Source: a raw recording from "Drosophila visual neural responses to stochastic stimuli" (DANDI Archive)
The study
The authors image neurons of the motion-detection circuit in the optic lobe of living fruit flies during visual stimulation. They alter ion channel expression in single cell types to ask how the timing of excitatory and inhibitory inputs affects the speed tuning of the direction-selective cells T4 (light edges) and T5 (dark edges).

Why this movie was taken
It is one recording of many, not chosen for its content. By its label, this female fly is a genetic control: the cac (calcium channel cacophony) RNAi transgene with no target cell type. T4 and T5 express GCaMP6f, brighter when calcium rises. Two-photon imaging, 930 nm. Left: fluorescence, fixed contrast. Right: dF/F against each pixel's 25th percentile in the clip, -87.6% (black) to +539.5% (white). The clip is the first 780 of 12762 raw frames, averaged in fours: 195 frames, about 0.31 s apart, 0 to 59.69 s, assuming the stated 13 Hz (a series header says 3 Hz). Scale not recorded; 1 px smoothing. Prior motion correction can leave jumps and black margins; 40 raw frames were moved back. Horizontal stripes or uniform flicker are probably stray stimulus light. The session included sine-wave gratings; stimuli and times in this clip are not stored.

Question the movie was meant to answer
When and where does calcium change in T4 and T5 neurons of a control fly during a visual stimulation session?

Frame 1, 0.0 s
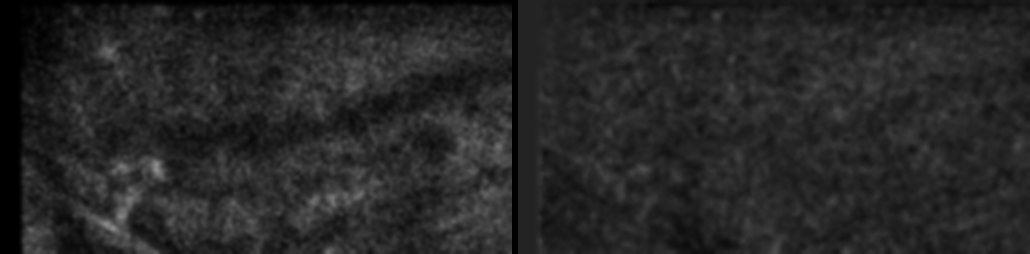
T4 and T5 are the fly's first direction-selective neurons, here a control population whose calcium channels should be intact, since the cac RNAi has no target cell type. From other work, T4 dendrites in medulla layer 10 collect light-edge signals and T5 dendrites in lobula layer 1 collect dark-edge signals. Each dendrite compares excitation and inhibition from neighbouring points in visual space, so motion in the preferred direction depolarises the cell and opens voltage-gated calcium channels. The axons end in the lobula plate, where four layers each receive one preferred direction. GCaMP6f reports the resulting calcium, smoothed over hundreds of milliseconds; the session asks when and where it rises as patterns move across the eye.

At the start, the neurons are close to resting calcium: dF/F is low and nearly uniform, with no layer or cluster standing out. Resting GCaMP outlines two broad bands of fine, densely packed processes, probably neuropil, separated by a dim oblique strip with little labelled material. Brighter spots and a thin fibre near one corner are probably axons or larger neurites with more indicator, since they barely stand out in dF/F. Which band holds dendrites and which holds terminals cannot be settled from this frame.

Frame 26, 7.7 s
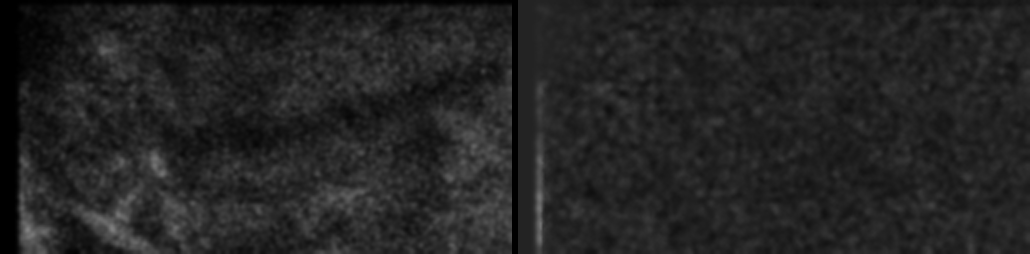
T4 and T5 show a weak, widespread rise at the very start, then settle to resting calcium. By 0.6 s dF/F is up by about a quarter across most labelled tissue, and one lower-band patch stands about 100% above its surroundings before fading by about 1.5 s. The widespread part drains away over some four seconds. It is larger in bright than in dim tissue, as expected of indicator rather than stray light, and one other control fly does the same. A response to the display starting is a reasonable guess, though a small change of depth could contribute.

From about 4.6 to 7.7 s no layer or cluster rises and holds. This quiet suits cells that are not being driven in their preferred direction: a blank or static screen would do it, and so would motion these cells do not prefer. From other work, T4 and T5 hardly respond to full-field flashes (PMC13211874), so even a changing screen could leave them silent. The thin streak at the field's edge is tissue slipping into the blank margin, not calcium.

The bright fibre near the corner is a forked process that keeps its shape throughout, which supports reading it as a neurite or small axon bundle whose brightness reflects indicator content, not activity.

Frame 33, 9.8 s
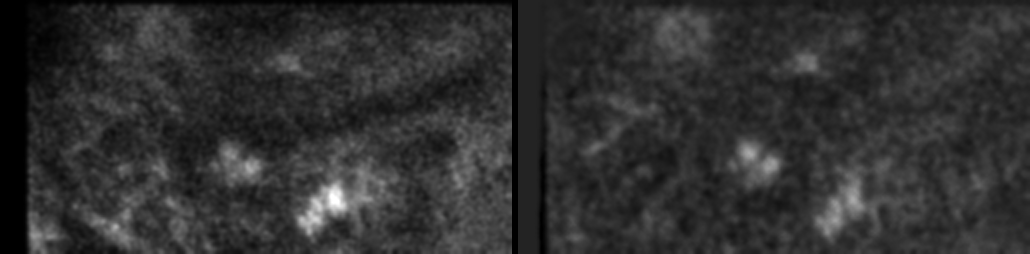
T4 and T5 neurites now leave rest in separate patches, the first strong and lasting local signal in the clip. A cluster of small bright puncta in the lower band is faint at 8.3-8.6 s, clear by 8.9-9.2 s and still bright at 9.8 s. A second cluster nearer the dim strip is just visible at 8.9 s and strengthens to 9.8 s, when two weaker patches and a thin branched process also rise in the upper band. Most of the neuropil changes much less.

Small groups of neighbouring cells are probably being driven while others stay quiet, as expected from retinotopic cells with small receptive fields. Other control flies on the same protocol also leave rest at about 8-9 s, so a visual stimulus probably starts or reaches their receptive fields then. The lag of the upper band could reflect a pattern reaching different parts of visual space.

The tissue slips slightly sideways over the same interval and the forked fibre loses definition, so a depth change may add to some rises. It would not explain why other flies respond at this moment.

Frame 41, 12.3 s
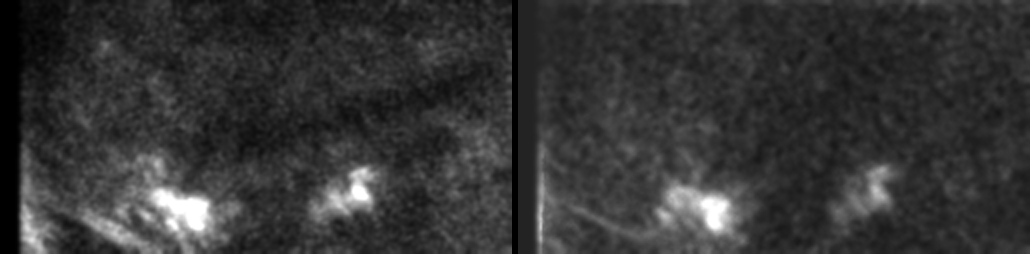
T4 and T5 activity now moves between groups of neurites: one falls silent, one stays active and a third switches on. The cluster near the dim strip peaks at 10.2-10.5 s and is nearly gone by 11.1 s, as are the patches in the upper band. The margin hardly moves over that time and the neighbouring cluster stays bright, so calcium being cleared after input ends explains this better than focus drift.

The lasting cluster extends away from its original end by 11.1-11.4 s, then loses brightness there first, as if drive passed to neighbouring terminals or dendrites. Meanwhile a new signal travels in from the margin. It is faint beside the margin at 11.4 s, an oblique streak at 11.7 s, a set of puncta nearer the fork at 12.0 s and a compact, much brighter cluster beside the corner fibre by 12.3 s, each earlier site dimming as the next lights up. An ordered march of this kind is what a pattern crossing retinotopic columns would produce, each group opening its calcium channels in turn. The tissue shifts slightly at 12.3 s, which probably explains the thin edge line but not so large a local rise.

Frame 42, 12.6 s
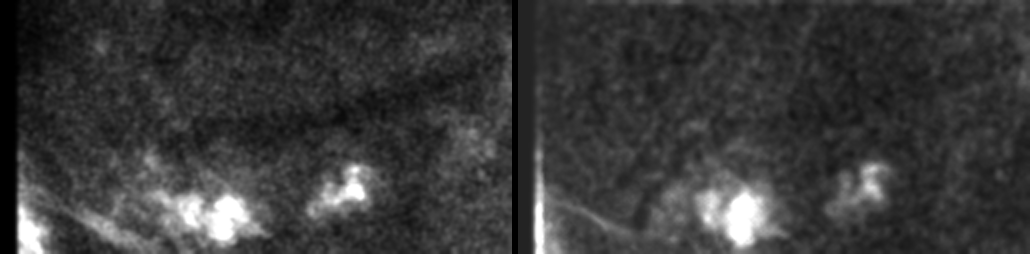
T4 and T5 calcium passes along the lower band here, from one group of neurites to the group beside it. The part of the newer cluster that was brightest at 12.3 s dims but stays visible, its end nearer the corner fibre fades further, and a stronger focus lights up just beyond it, on the side facing the older cluster. That older cluster keeps its shape and most of its brightness.

The tissue slips slightly the opposite way, as the margin and the older cluster show, so sideways motion cannot have carried the focus along. This strengthens the idea of a pattern crossing neighbouring retinotopic columns, each group opening its calcium channels in turn and then clearing calcium as drive moves on. A change in depth remains possible, but would have to affect one cluster and spare the other. The edge line and thin corner streak in dF/F probably come from the slip, not from calcium.

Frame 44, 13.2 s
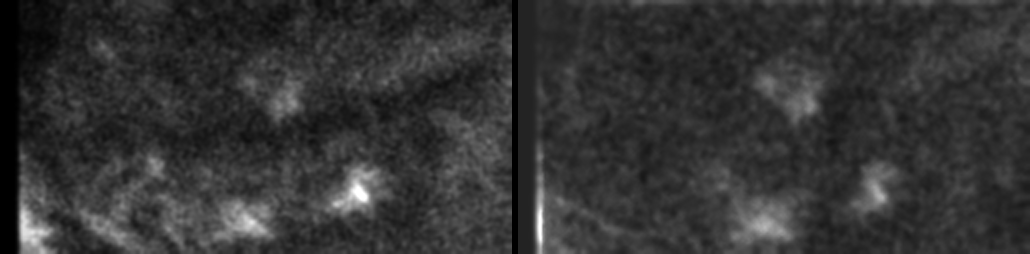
T4 and T5 activity in the newer lower-band cluster completes its passage and starts to decay, while a separate group switches on across the dim strip. At 12.9 s the lower cluster is still bright and has spread a little further toward the older cluster, as its end nearer the corner fibre fades. By 13.2 s a little under half of its dF/F is gone, probably because drive has ended and calcium is being pumped out. A loss of this size in 0.3 s fits GCaMP6f, whose calcium release proceeds at about 1-5 per second (PMC5138832), so no depth change is needed to explain it.

In the upper band, one punctum lights first at 12.9 s; by 13.2 s the signal is a broader patch, strongest on the side away from the corner fibre. That is the same direction of spread as in the lower band, so both groups may be following one moving pattern, though this is a guess. The older cluster dims only modestly, which argues against the whole field leaving focus.

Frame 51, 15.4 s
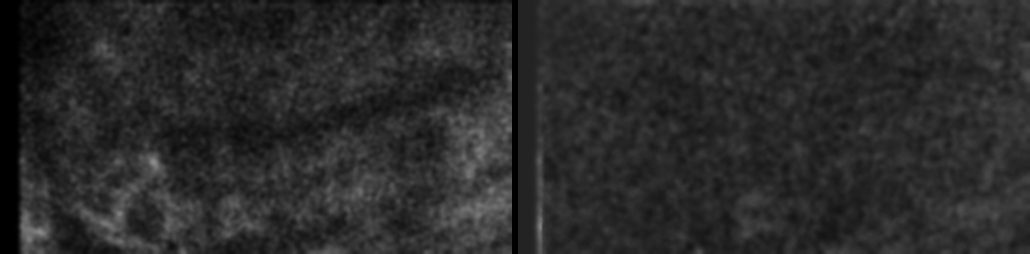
T4 and T5 return to near rest, with activity first passing out along both bands. By 13.5 s the upper patch is fading while an elongated stretch of neurites farther from the corner fibre brightens beside the dim strip. By 13.8 s that signal reaches still farther from the fibre, and by 14.2 s it is mostly gone. In the lower band an oblique stretch beyond the older cluster rises at 14.2 s, and signal reaches the band's far end by 14.5-15.1 s, weak but clearly above the resting noise. Activity has thus crossed the visible tissue, starting beside the margin, in about three and a half seconds, which strengthens the idea of one pattern crossing neighbouring retinotopic columns.

The two remaining lower-band groups dim together over about a second and are nearly lost by 14.8 s, each losing roughly half its signal every 0.3-0.4 s at first. That pace suits closed calcium channels, extrusion of calcium and its release from GCaMP6f. The fork and loop near the corner sharpen over the same period, so a return in depth may add to the loss, but would not readily explain one stretch rising as its neighbour falls.

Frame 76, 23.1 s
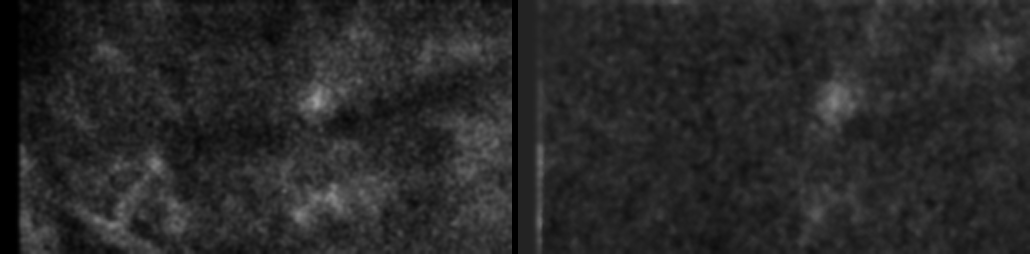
T4 and T5 become active again after a short rest, still in small groups that take turns rather than across whole bands. A few neurites rise weakly from 16.6 s. A branched lower-band cluster nearer the dim strip appears at 17.5-17.8 s, peaks at 19.1 s and is nearly at rest by 20.3 s. As it fades, a diffuse upper-band group farther from the strip rises at 19.7 s, peaks at 20.0-20.3 s and is almost gone by 20.9 s, so drive passes from one band to the other. A different upper-band patch, beside the strip, then lights up at 21.8 s together with lower-band puncta facing it and weaker signal at the upper band's far end. All peak at 22.2-22.5 s and are fading by 23.1 s.

The fork and loop stay recognisable throughout, so a large loss of focus is unlikely; calcium entering and being cleared explains these local changes better. The paired dF/F lines along the fork at 16.6 and 19.1 s are sideways slip.

These changes are slower than the passage at 11-15 s: neighbouring groups hand over in a second or more rather than in fractions of one. A second stimulus moving more slowly, or along another axis, across these retinotopic columns would explain that, but this is a guess.

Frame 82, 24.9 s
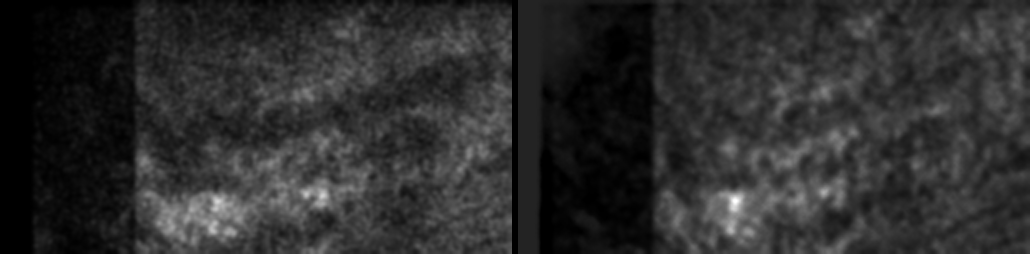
T4 and T5 activity now passes between neighbouring groups of neurites, from beside the margin, past the fork and into the lower band. Two linked clusters rise at 23.4 s and peak at 23.7 s. They fade by 24.0 s as signal appears around the fork, which fades in turn while a strong focus lights up in the lower band by 24.6 s. This is the route taken at 11.4-12.6 s, in the same order and at a similar pace, so a second pattern has probably crossed the same retinotopic columns in the same direction. The upper-band patch weakens meanwhile, as neurites farther along that band stay active.

The fork itself brightens at 24.0 s, so its earlier reading as inactive may be incomplete, although slipping tissue could contribute.

A widespread rise joins in: dF/F across most of the tissue is already climbing at 24.3-24.6 s and reaches nearly 50% at 24.9 s, when the view jumps and the corner tissue is lost. Because the rise starts before the jump, and other control flies without a jump show one at this time, broad calcium entry through the neuropil probably explains much of it, though depth may add. The lower-band focus is at its brightest at 24.9 s.

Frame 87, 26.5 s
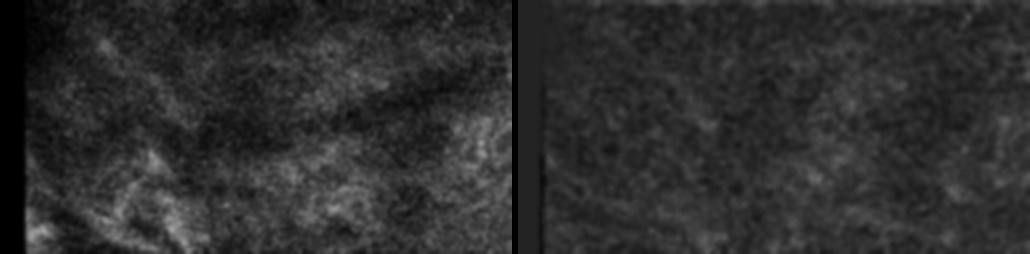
T4 and T5 pass their activity on to the upper band, and the whole tissue then drains slowly toward rest. The lower-band focus loses more than half its signal by 25.2 s, about the pace of GCaMP6f decay, when a hooked process lights up in the upper band. By 25.5 s a patch slightly farther from the corner fibre is active, and by 25.8 s diffuse signal lies farther still. This outward order continues the passage into the lower band, so drive is probably reaching further retinotopic columns, although the hook's sharp outline could also come from a neurite crossing the imaging plane.

The view near the margin is lost from 24.9 to 25.8 s and restored at 26.2 s, but the rest of the tissue stays in place throughout. The lost view comes from a jump in the stored recording, which does not by itself show that the brain moved.

Widespread dF/F is still about 29% at 26.2 s and 25% at 26.5 s, after the view has returned. It outlasts the jump and falls gradually, as a broad calcium signal being cleared would, so misalignment alone does not account for it.

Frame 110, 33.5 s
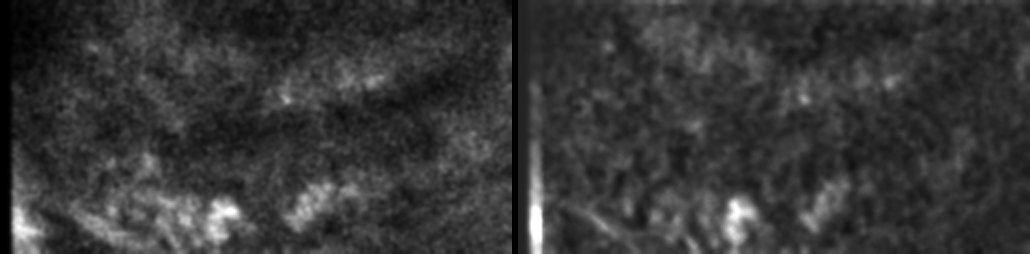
T4 and T5 rest briefly, then groups near the loop become active in slow succession before several sites rise at once. Neurites around the loop brighten faintly from about 28 s, and weak signal has spread just beyond it by 29.2-30.5 s. A compact focus there is strong at 31.1 s and mostly lost by 32.3 s, while its surroundings keep their place and texture, so a brief opening of calcium channels followed by clearance is the likelier cause. A neighbouring focus, farther from the loop, rises at 32.9 s and is stronger still at 33.5 s.

These are nearly the sites that lit up at 12.3-12.6 s, in the same order, but spread over almost two seconds instead of a third of one. The same retinotopic columns are probably being crossed again by something slower, or along another axis; this is a guess.

At 33.5 s an elongated lower-band cluster and a row of puncta along the upper band also rise, and dF/F climbs across the tissue. Other control flies begin a strong response at 33-34 s as well, so a new stimulus has probably begun. The tissue slips slightly at 33.5 s, which may sharpen some of the finer texture.

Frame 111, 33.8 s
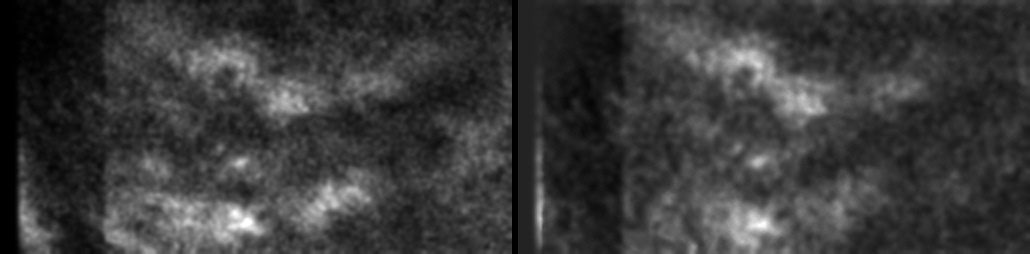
T4 and T5 neurites along much of the upper band brighten together here, the widest rise so far. An arched stretch and a broad patch beside the dim strip replace the row of puncta of 33.5 s, and a small spot appears below them, toward the lower band. Background dF/F across the tissue also climbs to more than 50%. Many neighbouring retinotopic columns are probably being driven almost at once, as a wide pattern could do.

The view jumps in part of this averaged frame and the tissue near the corner is dimmed, so nothing can be said about activity there. Elsewhere the tissue stays nearly in place. Other control flies show a widespread rise at the same moment without a jump, which favours calcium over a change of depth as its main cause, though neurites from another depth could still contribute.

The lower-band focus and the elongated cluster beyond it both lie farther from the fork than at 33.5 s. The tissue slips that way too, but by only about half as much, so activity has probably also moved to adjoining neurites.

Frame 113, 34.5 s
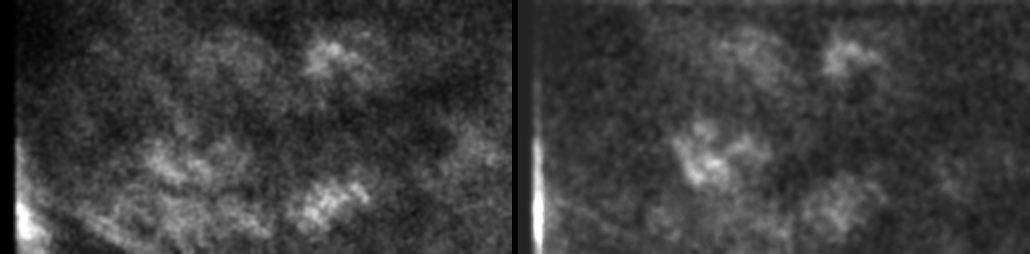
T4 and T5 activity moves to new groups of neurites, and the order makes real calcium signals more likely. Between 33.8 and 34.2 s the small spot between the bands grows into a broad, ring-like cluster while the upper-band patch beside the dim strip fades and the arch stays bright. Neighbouring cells probably opened their calcium channels as drive to the patch ended; a depth shift would not easily pick them out this way.

By 34.5 s the full view has returned. The arch and the lower-band focus have lost about half their signal or more, somewhat quick for GCaMP6f after channels close, so a small change of depth may add. The ring-like cluster stays active, now strongest on its side nearer the corner fibre, while a new upper-band focus lies farther from that fibre. With the elongated cluster holding its place, slip alone does not explain these opposite shifts. Cells preferring different directions could be responding, but one sweeping pattern is now less certain.

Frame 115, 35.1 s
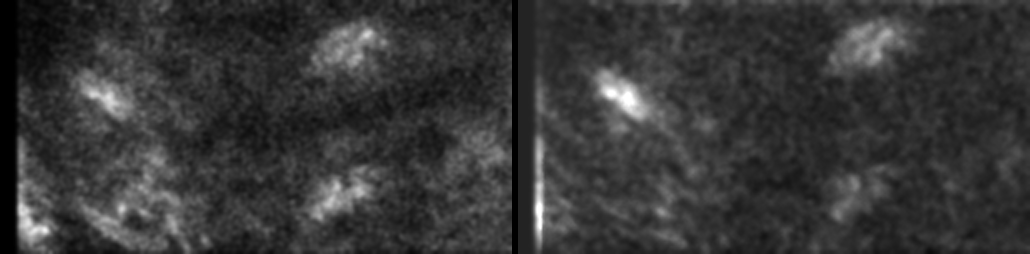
T4 and T5 drive leaves the ring-like cluster and passes to neurites nearer the blank margin, while the upper-band group stays active and advances the other way. The ring loses most of its dF/F by 34.8 s as a faint oblique streak appears between its site and the margin. By 35.1 s the streak's far end is a strong, compact focus, with a thin, faint trail, possibly a neurite, leading back toward the ring. The upper-band focus strengthens at 34.8 s, then dims at its near end and spreads farther from the corner fibre.

The tissue barely shifts sideways and the loop sharpens only modestly, so calcium entry into new cells probably explains this better than slip, although the ring's abrupt loss may include a depth change. These opposite progressions continue those at 34.5 s, which makes one uniform sweep still less likely; separate stimuli or cells with different preferred directions could produce them. The elongated lower-band cluster fades slowly, much of its remaining brightness probably being resting indicator.

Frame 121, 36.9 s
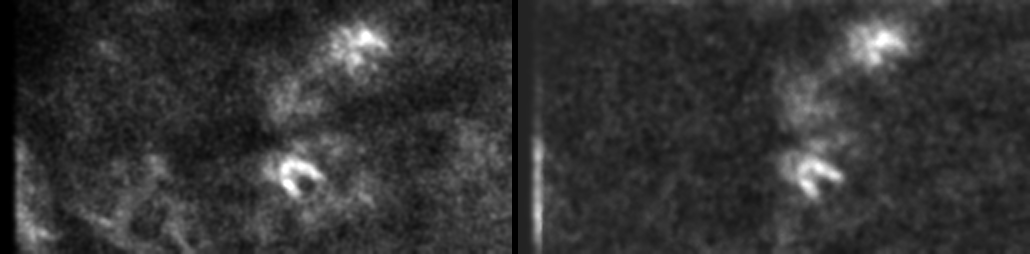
T4 and T5 drive ends in one group, persists in another and then recruits neurites on both sides of the dim strip. The focus near the margin fades over about 0.6 s and is lost by 36.0 s, as is most of the dF/F of the elongated lower-band cluster. This loss, with the tissue steady, suits channel closure and calcium clearance. The upper-band group instead stays active throughout and strengthens again from 36.3 s, so its cells are probably still being driven; clearance alone would have dimmed it.

Faint signals beside the strip at 36.3-36.6 s become a sharply hooked process in the lower band by 36.9 s, with a diffuse patch facing it in the upper band. The margin and loop hold their places, so calcium entry explains this better than slip. The near-simultaneous rise across the strip could mean shared input to matching retinotopic positions, or linked parts of the same cells; the frames cannot separate these.

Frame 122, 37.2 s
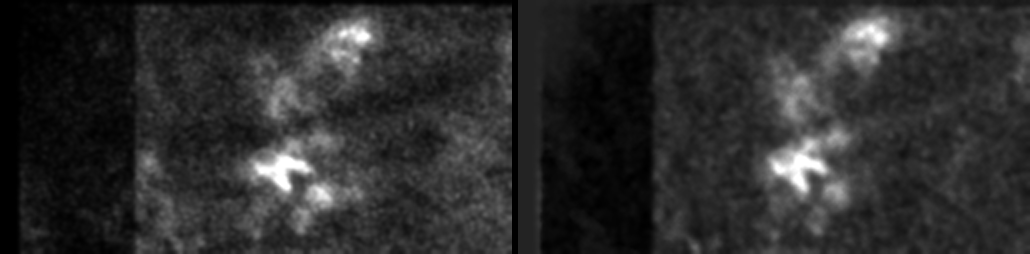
T4 and T5 activity at the strip probably spreads to neighbouring neurites in the lower band, while the groups already driven in the upper band stay active. The hooked process becomes a broader, branched cluster, and nearby signal strengthens both toward the dim strip and on the side away from it, as if calcium channels were opening in adjacent cells or in more branches of the same cells.

The view jumps in this averaged frame and the loop and corner tissue are lost for most of it, so the darkness there is missing view, not falling calcium. The hook, the facing patch and the upper-band focus all sit slightly nearer the corner, a small shared slip of the tissue rather than activity moving to new columns. The hook's change of shape may partly reflect blurring or another depth. The upper-band focus keeps its brightness, and dF/F does not rise across all the tissue, which favours real local calcium entry.

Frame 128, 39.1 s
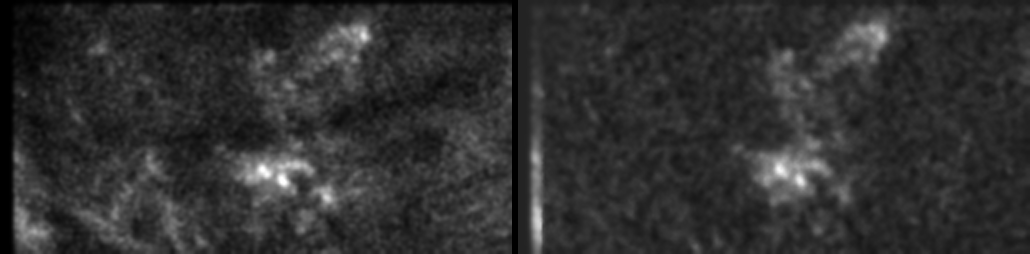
T4 and T5 drive weakens first in the upper band, while the lower-band cluster stays strongly active and no new group is recruited. All groups are brightest at 37.5-37.8 s. The upper-band focus then loses about half its signal by 38.5 s and the facing patch fades with it, as expected once channels close and calcium is cleared. The lower-band cluster loses only about a fifth by 38.8 s and still holds about 70% of its peak at 39.1 s, far slower than the decay of groups that simply switch off. Its cells are therefore probably still being driven.

The places of all three groups, and much of their signal, survive the return of the full view at 38.8 s, which supports real calcium in these neurites. Puncta sharpen at 37.5 s as fine dF/F texture rises, so a depth change may exaggerate the peak, and blur may add to the early fade.

Thin oblique processes run from the facing patch toward the strip at 37.8-38.5 s. They modestly favour linked parts of the same cells across it, though no continuous crossing can be traced.

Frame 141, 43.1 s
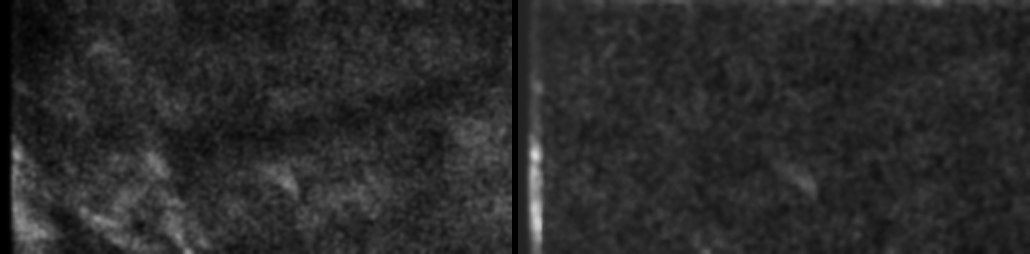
T4 and T5 drive ends first in the upper band and lingers in the lower-band cluster before most of the tissue returns to rest. The facing patch and the upper-band focus are nearly lost by 39.7 s. The lower-band cluster dims over the same interval but brightens again slightly and spreads along a neighbouring branch at 40.3 s, is still active at 41.2 s, and leaves only a faint streak by 43.1 s. GCaMP6f should shed most of its signal within about a second of channel closure, so this tail probably reflects weak continuing input, or repeated small calcium entries, rather than slow clearance. Faint upper-band streaks at 40.6-41.8 s may be a brief weak response.

These are nearly the sites active at 19-20 s, in the reverse order: then the lower cluster gave way to the upper focus, now the upper focus gives way to the lower cluster. A slow pattern crossing the same retinotopic columns the other way would do this, though it is a guess. The margin holds steady, although the fork's varying sharpness allows small depth changes. The two sides parting company weakens the idea that they are linked parts of the same cells, though calcium can differ between compartments of one neuron.

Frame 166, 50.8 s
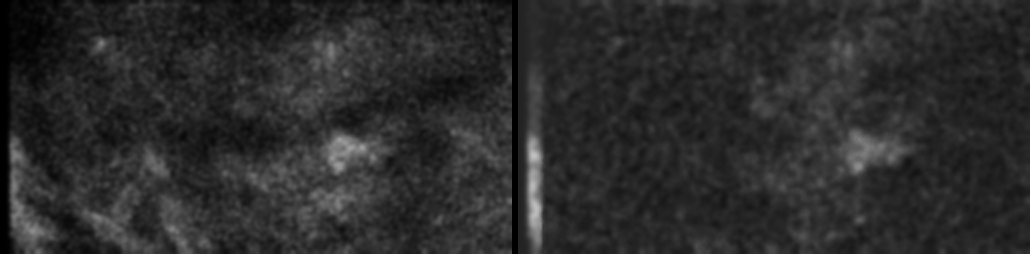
T4 and T5 rest only until about 44.3 s; activity then sweeps across both bands toward the margin, and a strip-side group stays active to 50.8 s. The far ends of both bands and one nearer lower-band cluster light up briefly at 44.9 s. By 45.8 s an upper-band patch nearer the fork is rising. At 46.2-46.5 s it is joined by a strong lower-band cluster near the loop, which is fading by 46.8 s. Signal then appears beside the fork at 47.1 s, as an oblique streak at 47.4 s, and nearer the margin by 47.7-48.0 s. This reverses the order seen at 11-15 and 23-25 s and repeats the margin-ward march of 34-36 s, so a pattern has probably crossed the same retinotopic columns in the opposite direction.

Overlapping the sweep, a lower-band stretch beside the strip becomes active at 46.8 s, reaches farther from the loop by 48.6-49.5 s with an upper-band patch facing it, and is brightest nearer its original site again at 50.8 s. Four seconds outlasts GCaMP6f decay, so calcium probably entered repeatedly or continuously. The loop blurs at 50.8 s, so a depth change may broaden the cluster's shape.

